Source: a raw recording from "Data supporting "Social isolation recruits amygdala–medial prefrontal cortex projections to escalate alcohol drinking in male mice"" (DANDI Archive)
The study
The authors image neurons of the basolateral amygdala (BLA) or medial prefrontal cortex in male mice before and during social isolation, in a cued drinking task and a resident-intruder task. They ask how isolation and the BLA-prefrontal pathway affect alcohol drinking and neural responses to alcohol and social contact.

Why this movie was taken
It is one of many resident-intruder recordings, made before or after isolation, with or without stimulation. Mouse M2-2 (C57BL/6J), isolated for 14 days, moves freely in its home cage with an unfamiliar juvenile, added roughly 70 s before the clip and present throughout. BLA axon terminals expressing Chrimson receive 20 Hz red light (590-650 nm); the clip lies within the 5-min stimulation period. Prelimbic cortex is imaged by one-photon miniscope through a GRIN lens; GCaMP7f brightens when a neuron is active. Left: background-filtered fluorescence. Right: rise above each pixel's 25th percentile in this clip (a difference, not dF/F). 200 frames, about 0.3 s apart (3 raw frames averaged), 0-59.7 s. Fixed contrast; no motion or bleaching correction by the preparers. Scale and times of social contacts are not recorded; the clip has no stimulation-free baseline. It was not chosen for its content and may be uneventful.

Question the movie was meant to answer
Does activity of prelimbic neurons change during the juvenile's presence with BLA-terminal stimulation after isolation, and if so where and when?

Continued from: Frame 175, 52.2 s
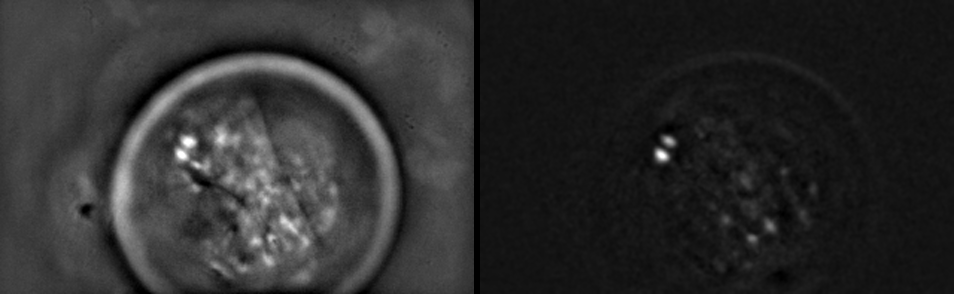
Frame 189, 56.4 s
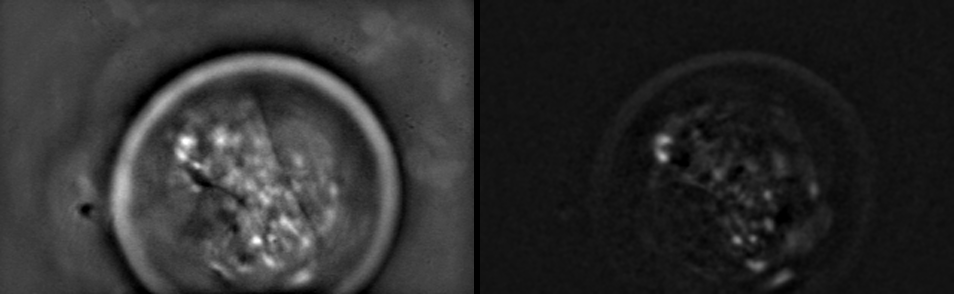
Prelimbic firing shifts from the left-hand pair to a cluster of lower cells, confirming at least two of the onsets I called provisional at 52.2 s. One lower-right neuron jumps to a bright peak at 52.8 s, then falls to half in just under 3 s. This is its third response at the same site, after 4.2 and 40.8 s, with similar brightness and a similar multi-second decline each time, so the decline is probably calcium clearing after a burst rather than tapering firing. Small cells to its left join at 53.4-53.7 s and weaken by 55.8 s; they occupy the places of the row that lit up together at 33.6 s, so these cells have been co-recruited twice. The cell just below them dips at 53.7 s and recovers by 54.9-55.2 s, when a neuron higher up also peaks. The source at the lower-right edge, active near 36 s, brightens again from about 53.1-54.3 s and persists; a second one beside it along the bottom edge starts at 55.5 s.

The left-edge neuron eases while its partner fades faster until 54.9 s, so their firing is only loosely coupled. At 56.4 s paired bright and dark patches mark tissue shift, leaving the partner's apparent rebound and several new spots uncertain.

This clustered but staggered recruitment suggests shared phasic input, perhaps social or motor, rather than uniform following of 20 Hz BLA drive.

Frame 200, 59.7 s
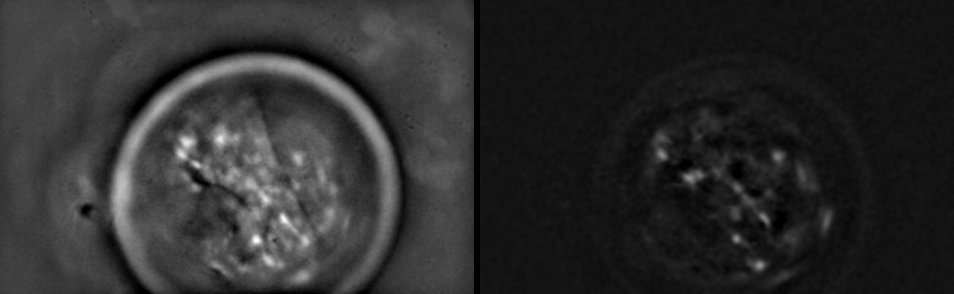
Prelimbic firing moves once more as the clip ends, leaving the left-hand pair for a few lower cells and weak sources elsewhere. The left-edge neuron and its partner both dim; the partner loses its apparent rebound by 57.6 s, so displacement probably contributed to it. One small lower cell peaks around 57.0-57.6 s and then fades slowly, while its right neighbour is nearly gone by 57.6 s. The newer source along the bottom edge stays bright and strengthens again near 58.5 s, which points to continued firing.

In the upper right, a faint patch strengthens gradually from about 56 s and is compact by 59.7 s, a credible onset. A patch beside the dark vessel grows from about 57.6 s, but its jump at 59.7 s coincides with fresh tissue shift. A diagonal chain, present from 57.0 s, may be aligned cells, a process or a displaced edge. The lower-right-edge source fades slowly, as it did after its bout near 36 s, which supports its being a cell. Another elongated source strengthens at the right margin from about 57 s.

Over the minute, activity changed by turnover among cells, some of them recruited more than once, without a sustained population-wide rise; the contribution of BLA drive or the juvenile cannot be separated here.

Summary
Prelimbic neurons combine local excitation and inhibition with long-range input, including the BLA axons driven here at 20 Hz. GCaMP7f reports each cell's recent spiking, smoothed over seconds. Over the minute, strong firing passed among small groups of cells while most stayed weakly active. A central neuron peaked at 2-3 s and then declined; an upper neuron took over from about 6 s. A lower neuron fired in two steps at 12-15 s, with other onsets clustered near 15 s. Activity was weak and scattered from about 19 to 26 s. An upper-left cell and another lower neuron fired abruptly at 26-27 s, and two upper neurons climbed from 27.6 s to about 30.5 s. Activity then passed to the bottom and lower-right edges at 31-37 s, dispersed, and concentrated in a left-edge neuron by 45 s and its partner by 49.5 s. Lower cells fired at 52-56 s before the clip ended weakly. Several cells were used more than once: one lower-right neuron responded at 4, 41 and 53 s with similar brightness. Changing recurrent, social or motor input probably selected the cells.

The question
The movie answers it partly. Individual neurons clearly change: compare the central neuron at 0.0 s, lower cells at 16.2 s, and upper and lower cells at 29.1 s with the weak, dispersed activity at 42.6 and 59.7 s. Changes occur across the cluster, with no sustained population-wide rise: on average 11-16% of detected sources are raised in each 10 s. However, background filtering and percentile subtraction could hide a broad or constant elevation, and tissue shift of up to about one display pixel makes faint changes unreliable, especially at 5, 9, 24-30 and 48 s. The movie cannot say whether BLA stimulation, the juvenile or isolation caused any change, because it has no stimulation-free baseline, contact times or pre-isolation comparison. A recording of this mouse before isolation, and one of another isolated mouse on a day without stimulation, show similar turnover, so turnover by itself is not a sign of BLA drive. Single clips cannot test for differences in amount.

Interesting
First, signals rise within a second or a few and fall over several seconds. Isolated transients lose half their height in about 1.7 s (median), much slower than the 0.3 s reported for GCaMP7f in visual cortex (PMC10060165), and the unstimulated recording is similar (2.0 s). Slow clearance after bursts may therefore explain much of the decline, and weakening BLA transmission is not needed. Only the slowest, such as the central neuron's 5 s half-decline, hint at tapering firing. I am fairly sure of the time course but not the cause. Spike inference calibrated for these cells would test it.

Second, some cells start together more than once. A row of small lower cells fired together at 33.6 and 53.5 s, and neighbours start together at 27.6 s or overlap loosely at 49-56 s. They may share input or local connections. My confidence is low to moderate, since two coincidences may be chance and blurred signal can mimic pairing. Motion-corrected, demixed traces over the full 5 min could be tested against shuffled controls.

Third, some onsets fall near tissue shifts, for example at 26-27 s and 52 s. The 26-27 s rises survive motion correction, so firing could accompany movement or social approach. In other mice, many prefrontal neurons raise or lower their activity at the onset of social interaction (PMC8118626). My confidence is low, because displacement itself alters the signal. Synchronized video and head accelerometry, with and without the juvenile and light, would separate these.

